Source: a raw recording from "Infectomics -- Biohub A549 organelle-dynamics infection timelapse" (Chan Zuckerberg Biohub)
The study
A collection of 3D timelapses of live A549 human lung adenocarcinoma cells carrying organelle reporters, imaged on the Mantis label-free and light-sheet microscope to follow organelles with and without flavivirus infection. With this marker, uninfected control and Zika virus (MOI 5) wells were filmed, 8 fields each.

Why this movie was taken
It is one uninfected control field, with no virus or vehicle added; nobody chose it for what it shows. Top: fluorescence projection, green = G3BP1 (cytosolic; gathers in stress granules), magenta = mCherry viral infection sensor. From general knowledge, not the record, such sensors are anchored in the endoplasmic reticulum and move into the nucleus once cut by the viral protease. Bottom: label-free phase, same field, one plane. 100 frames, 10 min apart, 15 to 31.5 h after the plate's other wells were infected; 0.189 µm per pixel. The projection may not span the cells' whole depth; it is reduced in size, shown at gamma 0.7 with fixed contrast, and the brightest parts can saturate. Bleaching, drift and focus are uncorrected. Fields of one well may overlap.

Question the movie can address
How do G3BP1, the sensor and the cells' appearance behave over time without added virus?

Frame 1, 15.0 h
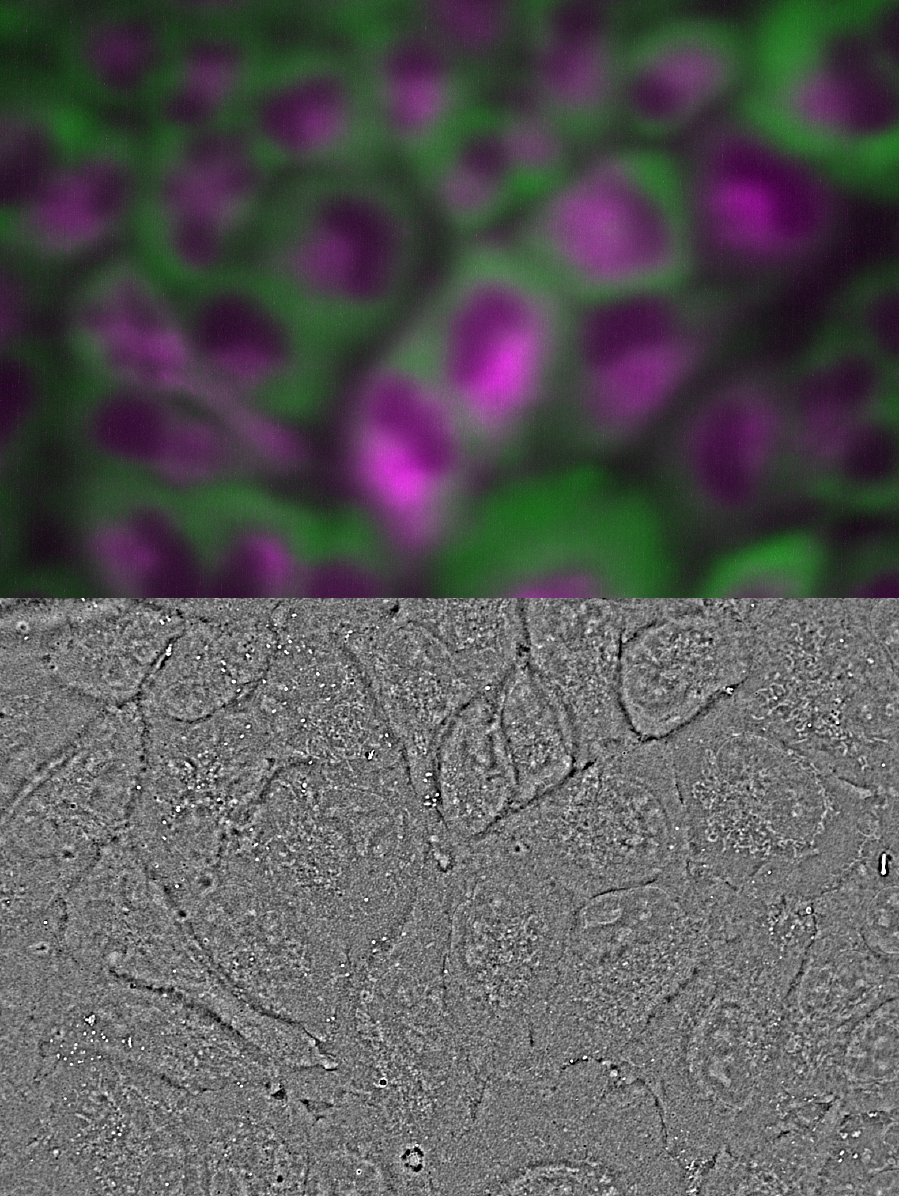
These A549 lung adenocarcinoma cells form a nearly confluent epithelial sheet, and each carries two reporters of how it would respond to infection. G3BP1 is an RNA-binding protein that stays dispersed in the cytosol while translation runs normally. When stress stalls initiation, released mRNAs bind it and the two condense into stress granules. The mCherry sensor is probably tethered to the ER until a flaviviral protease cuts it and frees the fluorophore to enter the nucleus. No virus was added here, so the field tests how steady both readouts stay through growth, crowding and imaging alone.

The cells look unstressed at this point. G3BP1 fills the cytoplasm smoothly, spares the oval nuclei and forms no visible granules, although the fluorescence is blurred enough to hide small ones. Its level differs widely between neighbours, probably reflecting uneven expression and cell thickness. The sensor concentrates in a patch at one side of many nuclei, consistent with dense juxtanuclear membrane. Weaker signal over the nuclei could be ER above or below them or a little uncut sensor background, so it need not mean cleavage. In phase, most cells are flat and spread, with organelle-rich, granular cytoplasm; two compact, sharply bordered cells lie side by side and may be recent daughters.

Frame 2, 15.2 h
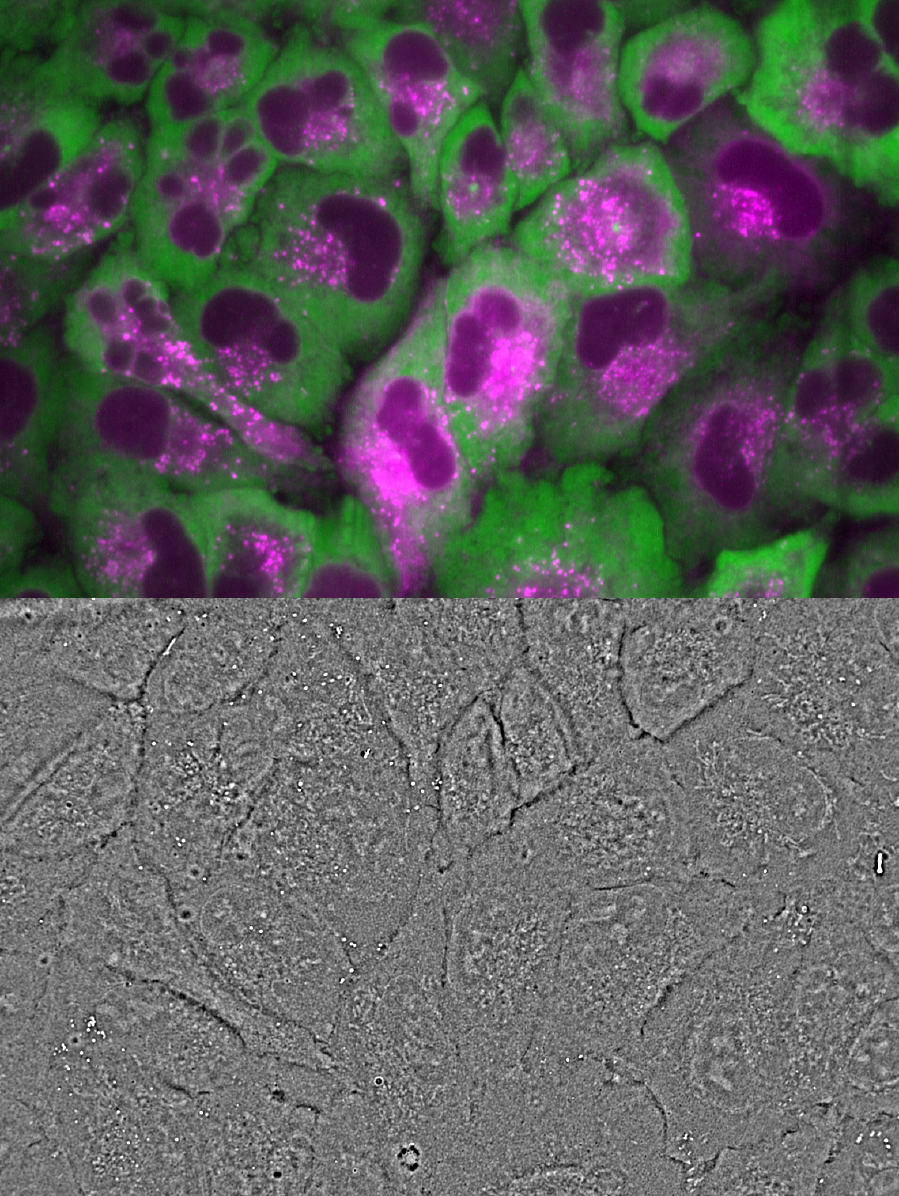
The cells have probably changed little in these ten minutes: phase shows almost the same outlines, and the fluorescence has simply come into focus. G3BP1 is smooth through the cytoplasm with no scattered stress granules, now stronger evidence that translation is running normally. Two cells have a single G3BP1-rich dot amid their sensor puncta, perhaps at the centrosome, which is unlike the many granules stress usually produces.

The sensor patch I read as dense membrane resolves largely into puncta beside the nucleus. These are probably lysosomes or late endosomes, which gather around the microtubule-organizing centre; mCherry resists acid and proteolysis, so sensor turned over by autophagy could build up there. The nuclei stay darker than these clusters, so the sensor looks mostly uncut; nuclear signal is highest in the two strongest expressers, suggesting background that scales with expression.

The nuclei are not simply oval, as I wrote: many are kidney-shaped or lobed, and some cells show several nuclear bodies. These could be separate nuclei left by earlier faulty divisions or the lobes of one deeply folded nucleus, which a single view cannot tell apart.

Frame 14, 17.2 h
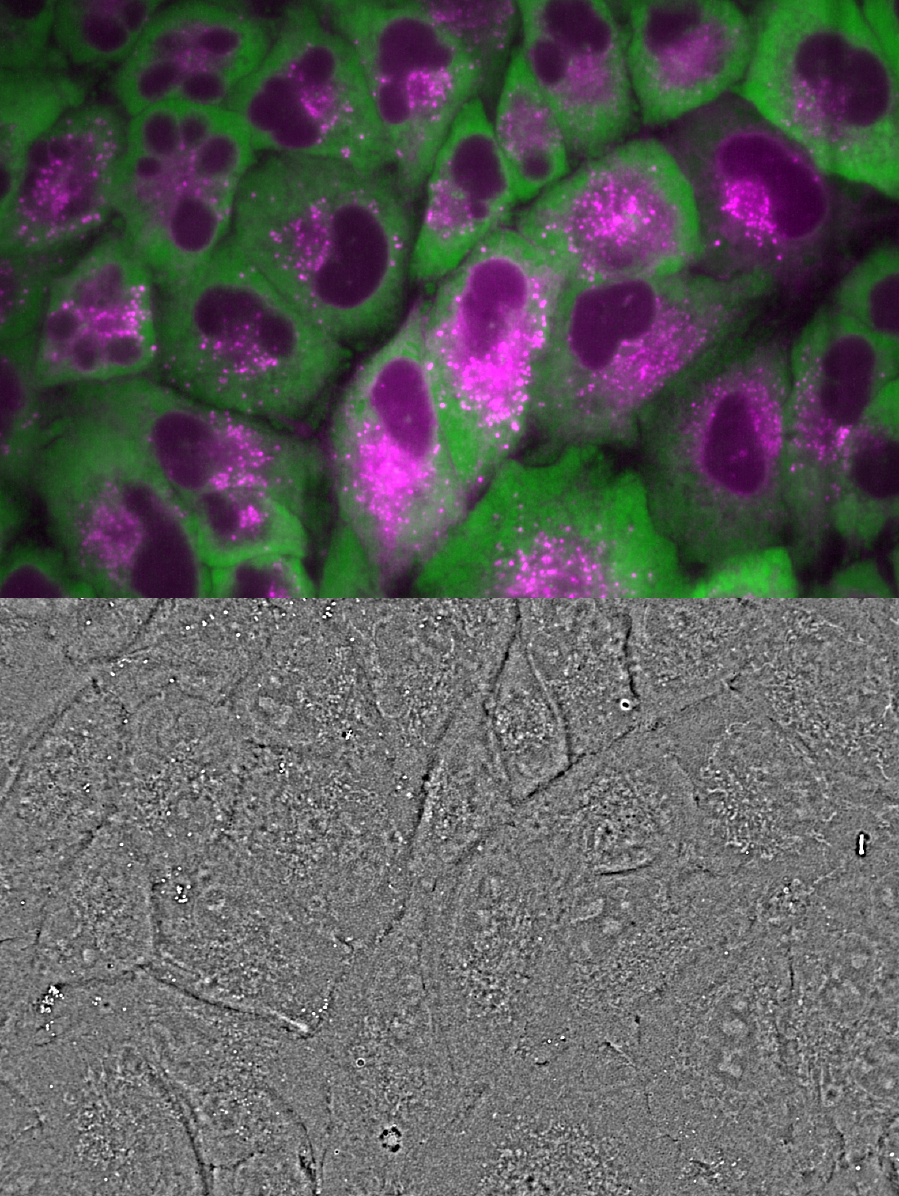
The sheet is remodelling without switching on a stress response. The multinucleate cell that trailed a long process between its neighbours at 15.2 h has nearly withdrawn it. The process lost most of its sensor puncta within about half an hour and thinned over the next hour, while neighbours closed in along the seam; by 17.2 h only a fine thread with a bright foot remains in phase. This is probably actomyosin-driven tail retraction against a last adhesion, with the puncta carried back along microtubules or by cytoplasmic flow.

Lower in the sheet, a flat cell divided. It pulled in its edges by 15.5 h and was round by 15.7 h, with sensor vesicles curved around a centre that no longer held a clear nucleus. By 16.0 h two small round cells abutted there, one cut off by the field edge, and the G3BP1-rich inner one then flattened and regained a nucleus. Chromosome separation fell between frames. Of the compact pair, the left cell has spread while the right keeps its sharp border.

G3BP1 forms no scattered granules through this, and the sensor remains mainly outside nuclei. Lobed nuclei turn rounder and back between frames, so some lobing reflects deformation or viewing angle rather than fixed damage.

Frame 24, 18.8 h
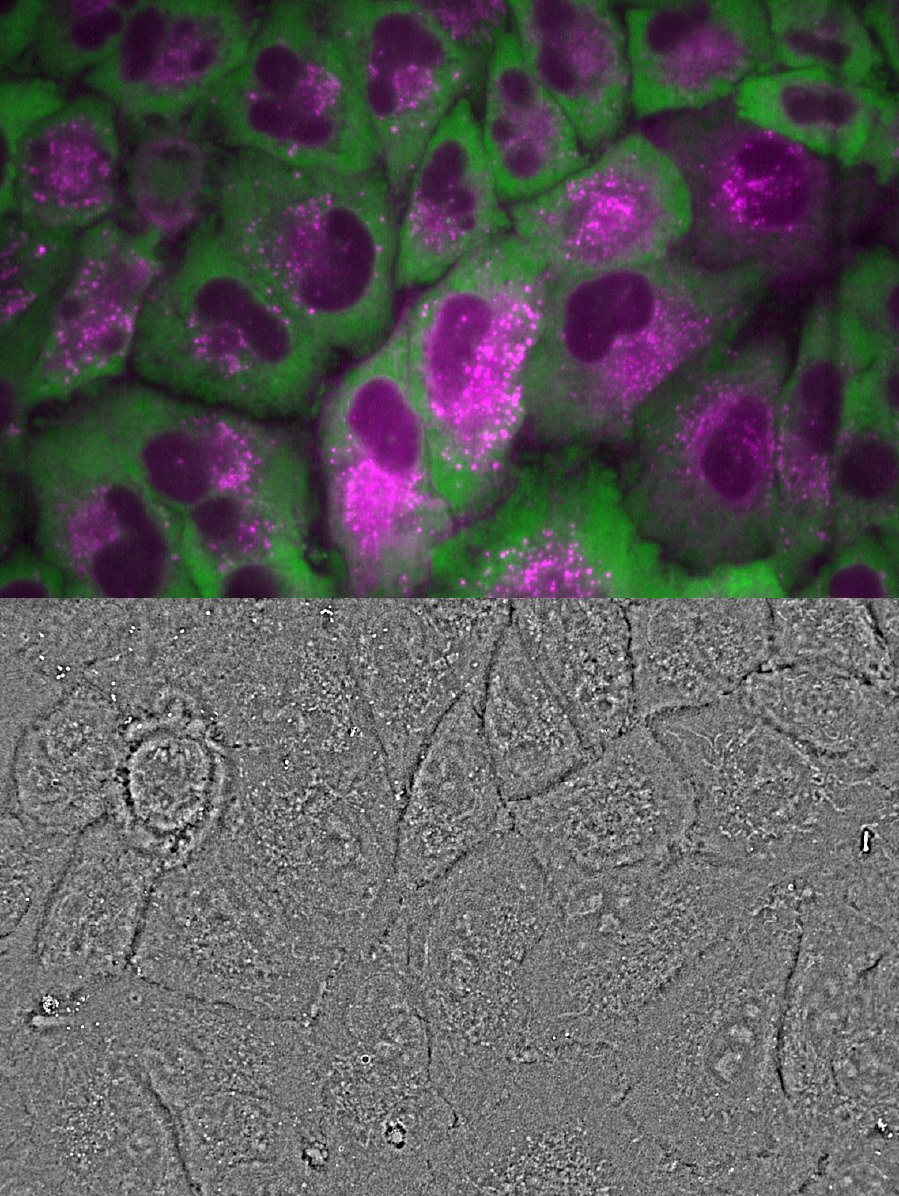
The sheet is still proliferating, and two neighbours' divisions are at different stages. The G3BP1-rich cell at the upper edge was round by 18.3 h, and by 18.8 h two flattening daughters lie side by side, each with a narrow nucleus parallel to the other, as expected soon after anaphase. This is a clearer division than the earlier one, where chromosome separation fell between frames.

The cell with a rosette of nuclear bodies also rounded up, between 18.2 and 18.3 h, and lost its separate nuclei, probably through nuclear envelope breakdown. At 18.8 h it is still one body with a rough, blebbing margin, and its sensor vesicles surround a G3BP1-filled centre, as expected if a spindle region excludes them. Half an hour in mitosis is not unusual, so there is no sign yet of the delay that extra centrosomes could cause; early death is a less likely alternative. Neighbours are spreading into the gap it left.

Both cells dimmed on rounding, probably because they rose out of the projected depth, since the daughters are bright again. G3BP1 stays granule-free in the spread cells, and the sensor shows no new nuclear accumulation.

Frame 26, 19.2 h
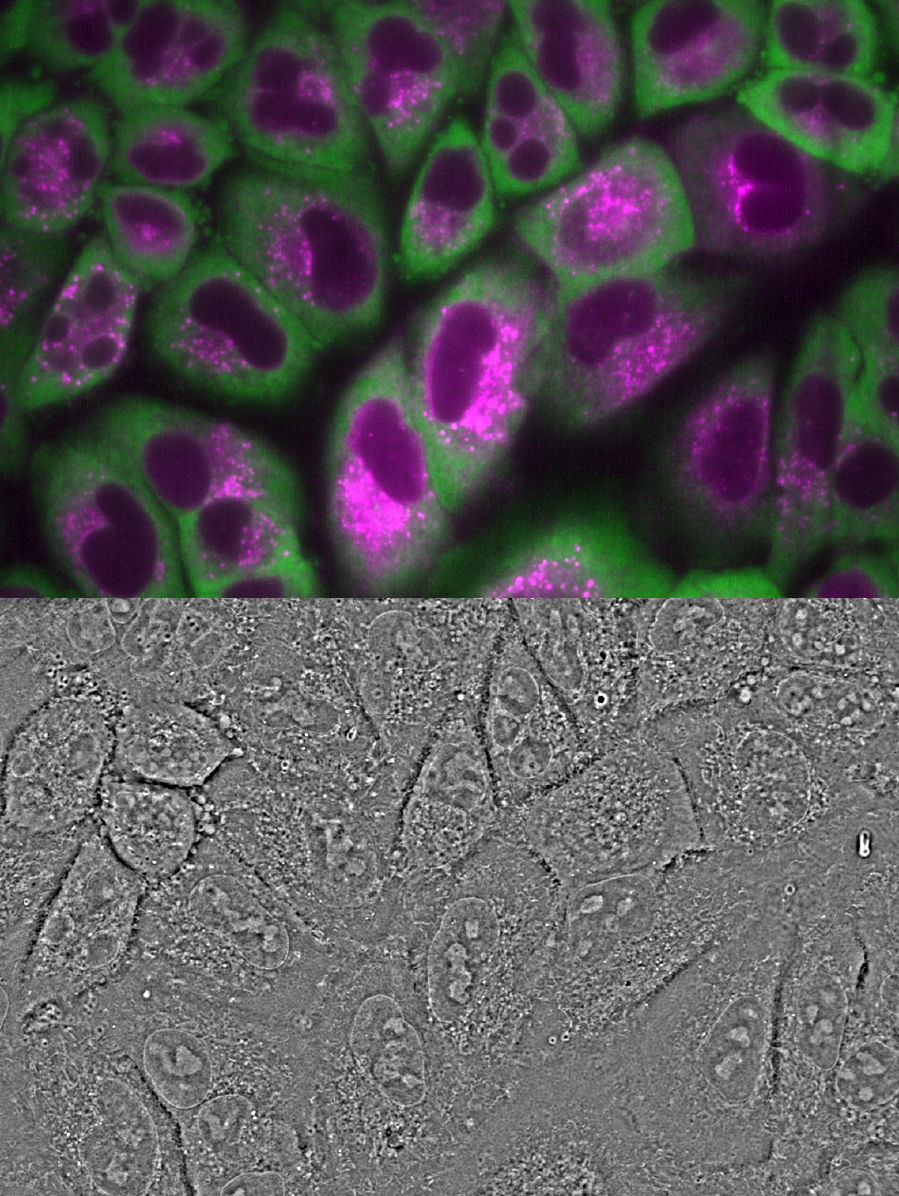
The rounded cell with the former rosette of nuclear bodies has completed mitosis, splitting into two. It was still one body at 18.8 h, had a deep furrow between two lobes by 19.0 h, and by 19.2 h is two compact daughters with sharp borders and one main nucleus each. This rules out the death I offered as an alternative, and no third daughter is visible. If it carried extra centrosomes, they probably clustered into two poles, though small chromosome losses would go unseen. The blebs along its margin fit the cortical contractility of cytokinesis.

The earlier daughters at the upper edge have swelled their narrow nuclei into paired lobes, so lobing can arise as nuclei rebuild after division.

Elsewhere the focal plane has probably risen to mid-nucleus: nucleoli and envelopes sharpen, while phase still shows cytoplasm across the new fluorescence gaps, so this is not retraction. G3BP1 remains without stress granules, and the sensor stays mainly outside nuclei.

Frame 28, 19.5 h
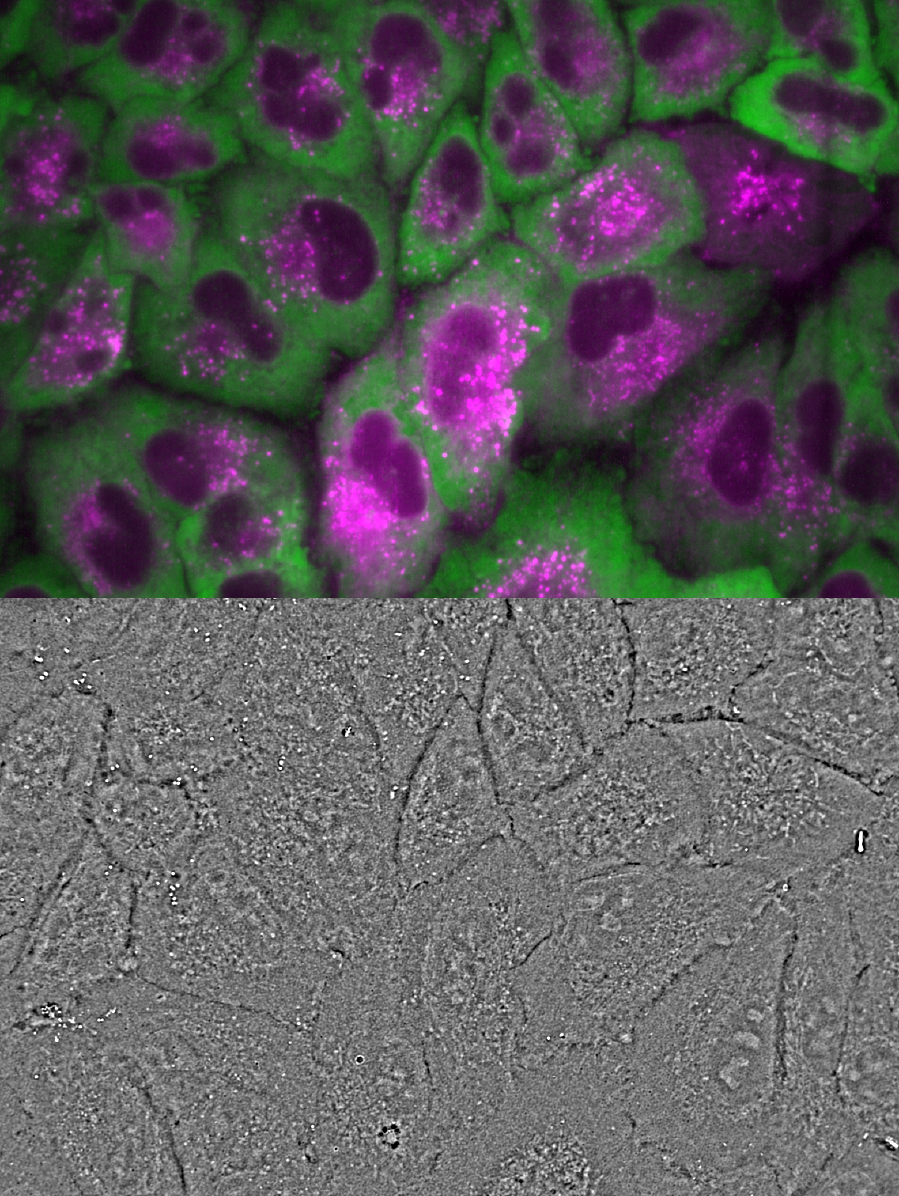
The sheet stays unstressed, and the G3BP1-poor cell at the upper right is probably entering mitosis. Its large notched nucleus is still clear at 19.3 h, but by 19.5 h, at similar focus, no nuclear outline remains: weak sensor signal fills the former nuclear area and vesicles scatter across it, as expected once the envelope breaks down. Its outer border sharpens at the same time, so the cell is probably starting to pull in its edges.

The former rosette cell's daughters look flatter, with fainter borders, consistent with respreading. Their nuclei, simple at 19.2 h, already show two or three lobes, so this lineage rebuilds lobed nuclei within half an hour of division.

Most other change since 19.2 h comes from the focal plane dropping toward the cells' base. G3BP1 now extends through thin lamellae that nearly meet, supporting the view that the earlier gaps were unsampled cytoplasm, and the lower view still shows no scattered stress granules. One strong sensor expresser's smooth, oval nucleus appears lobed lower down, so apparent lobing depends partly on height. Its neighbour's nucleus now has vesicles over it and looks brighter, probably because vesicles and cytoplasm lie beneath; this need not indicate cleavage.

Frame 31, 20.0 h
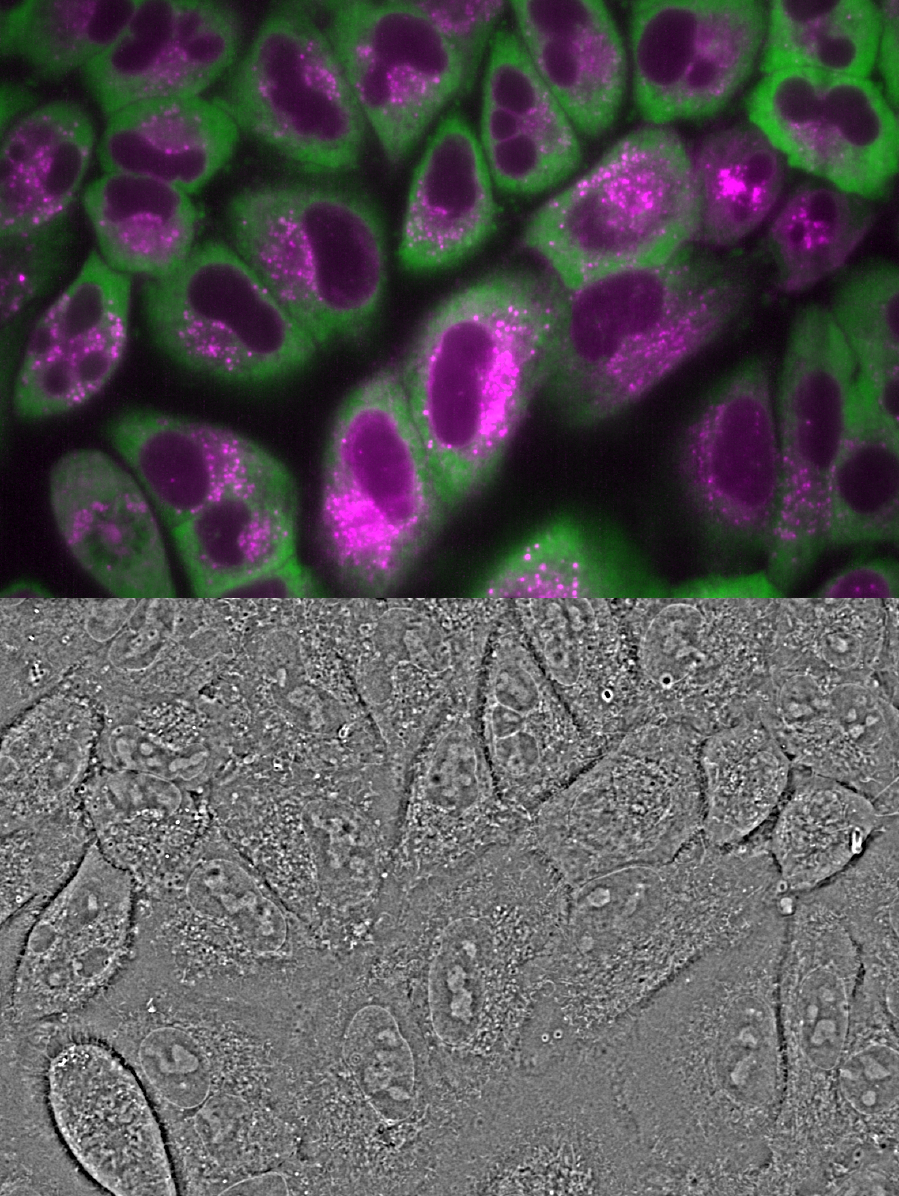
The G3BP1-poor cell divided within this half hour, confirming the mitosis suggested by its lost nucleus and sharpening edge at 19.5 h. It is a sphere at 19.7 h, with sensor vesicles ringing a darker centre where the spindle and chromosomes probably exclude them. By 19.8 h a furrow splits it into two lobes with a group of vesicles in each, and the margin is rough, probably blebbing. By 20.0 h two compact, sharply bordered daughters each hold small dark nuclear lobes with vesicles clustered between them. Both inherited vesicles, which probably regrouped around the new microtubule-organizing centres. Loss of the nucleus and cleavage are only about twenty minutes apart.

A flat cell at the lower left is following. It still had a nucleus at 19.8 h, but by 20.0 h it has become a tall oval without a clear nucleus, and G3BP1 reaches the former nuclear area, consistent with envelope breakdown. The fine fringe at its border is probably retraction fibres that keep it anchored.

The dark gaps reflect focus rising again, since phase still shows cytoplasm there. No scattered G3BP1 granules or new nuclear sensor accumulation appear.

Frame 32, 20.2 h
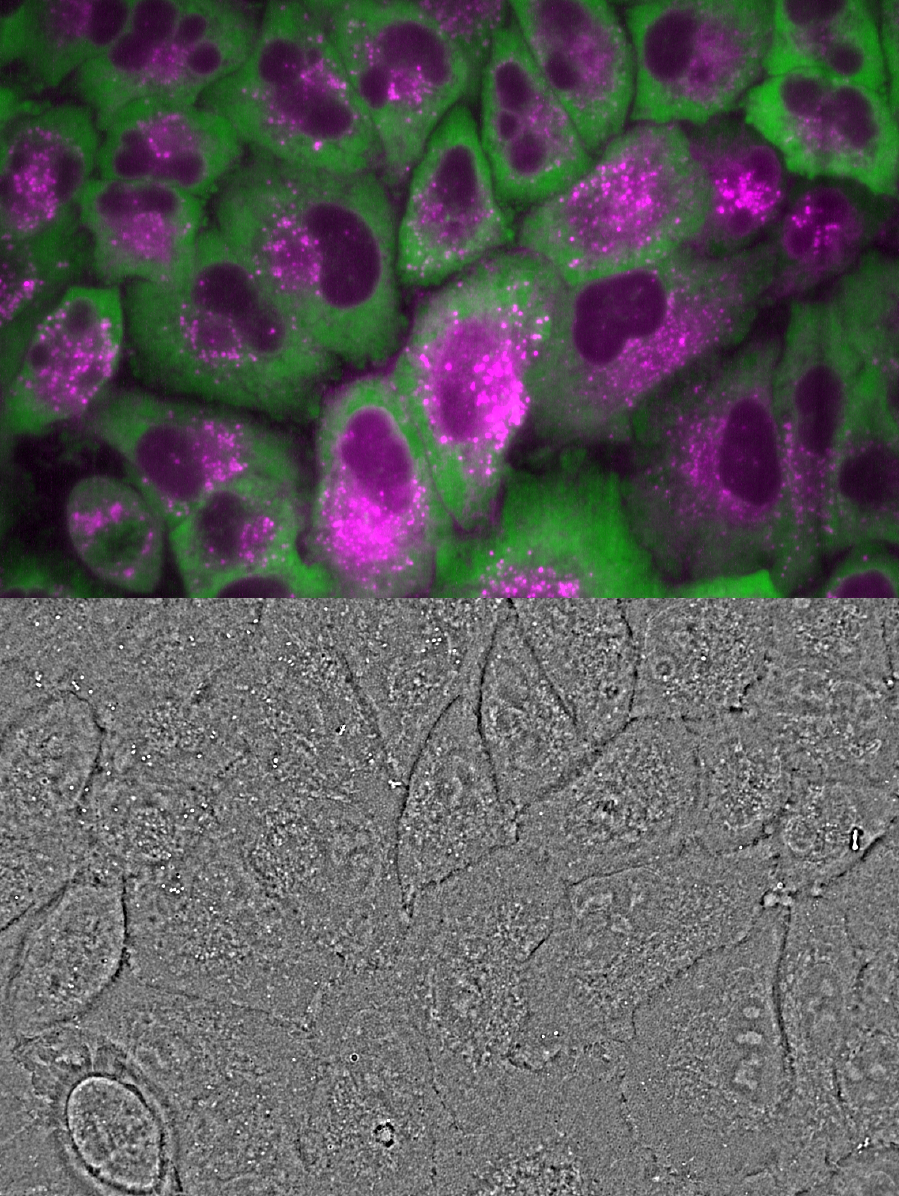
The flat cell at the lower left has committed to mitosis. It went from a tall oval to a compact, nearly spherical body in about ten minutes, probably as cortical actomyosin tension and osmotic swelling round it up while its focal adhesions come apart. The fringe I guessed was retraction fibres is now clearer, with fine strands radiating from the cell onto its former footprint. In other adherent cells such fibres keep the mitotic cell anchored and help orient its spindle. Its sensor vesicles sit mostly to one side of a darker centre, probably pushed aside by spindle and chromosomes, with no furrow yet.

Focus has dropped toward the base again, and lamellae fill most of the earlier gaps. The space around the rounding cell stays dark, so there the cytoplasm really did withdraw. Vesicles overlying the central cell's nucleus again fit a layer beneath it, not sensor cleavage.

The G3BP1-poor daughters show fainter borders, perhaps early respreading. G3BP1 forms no scattered granules, even in the rounding cell.

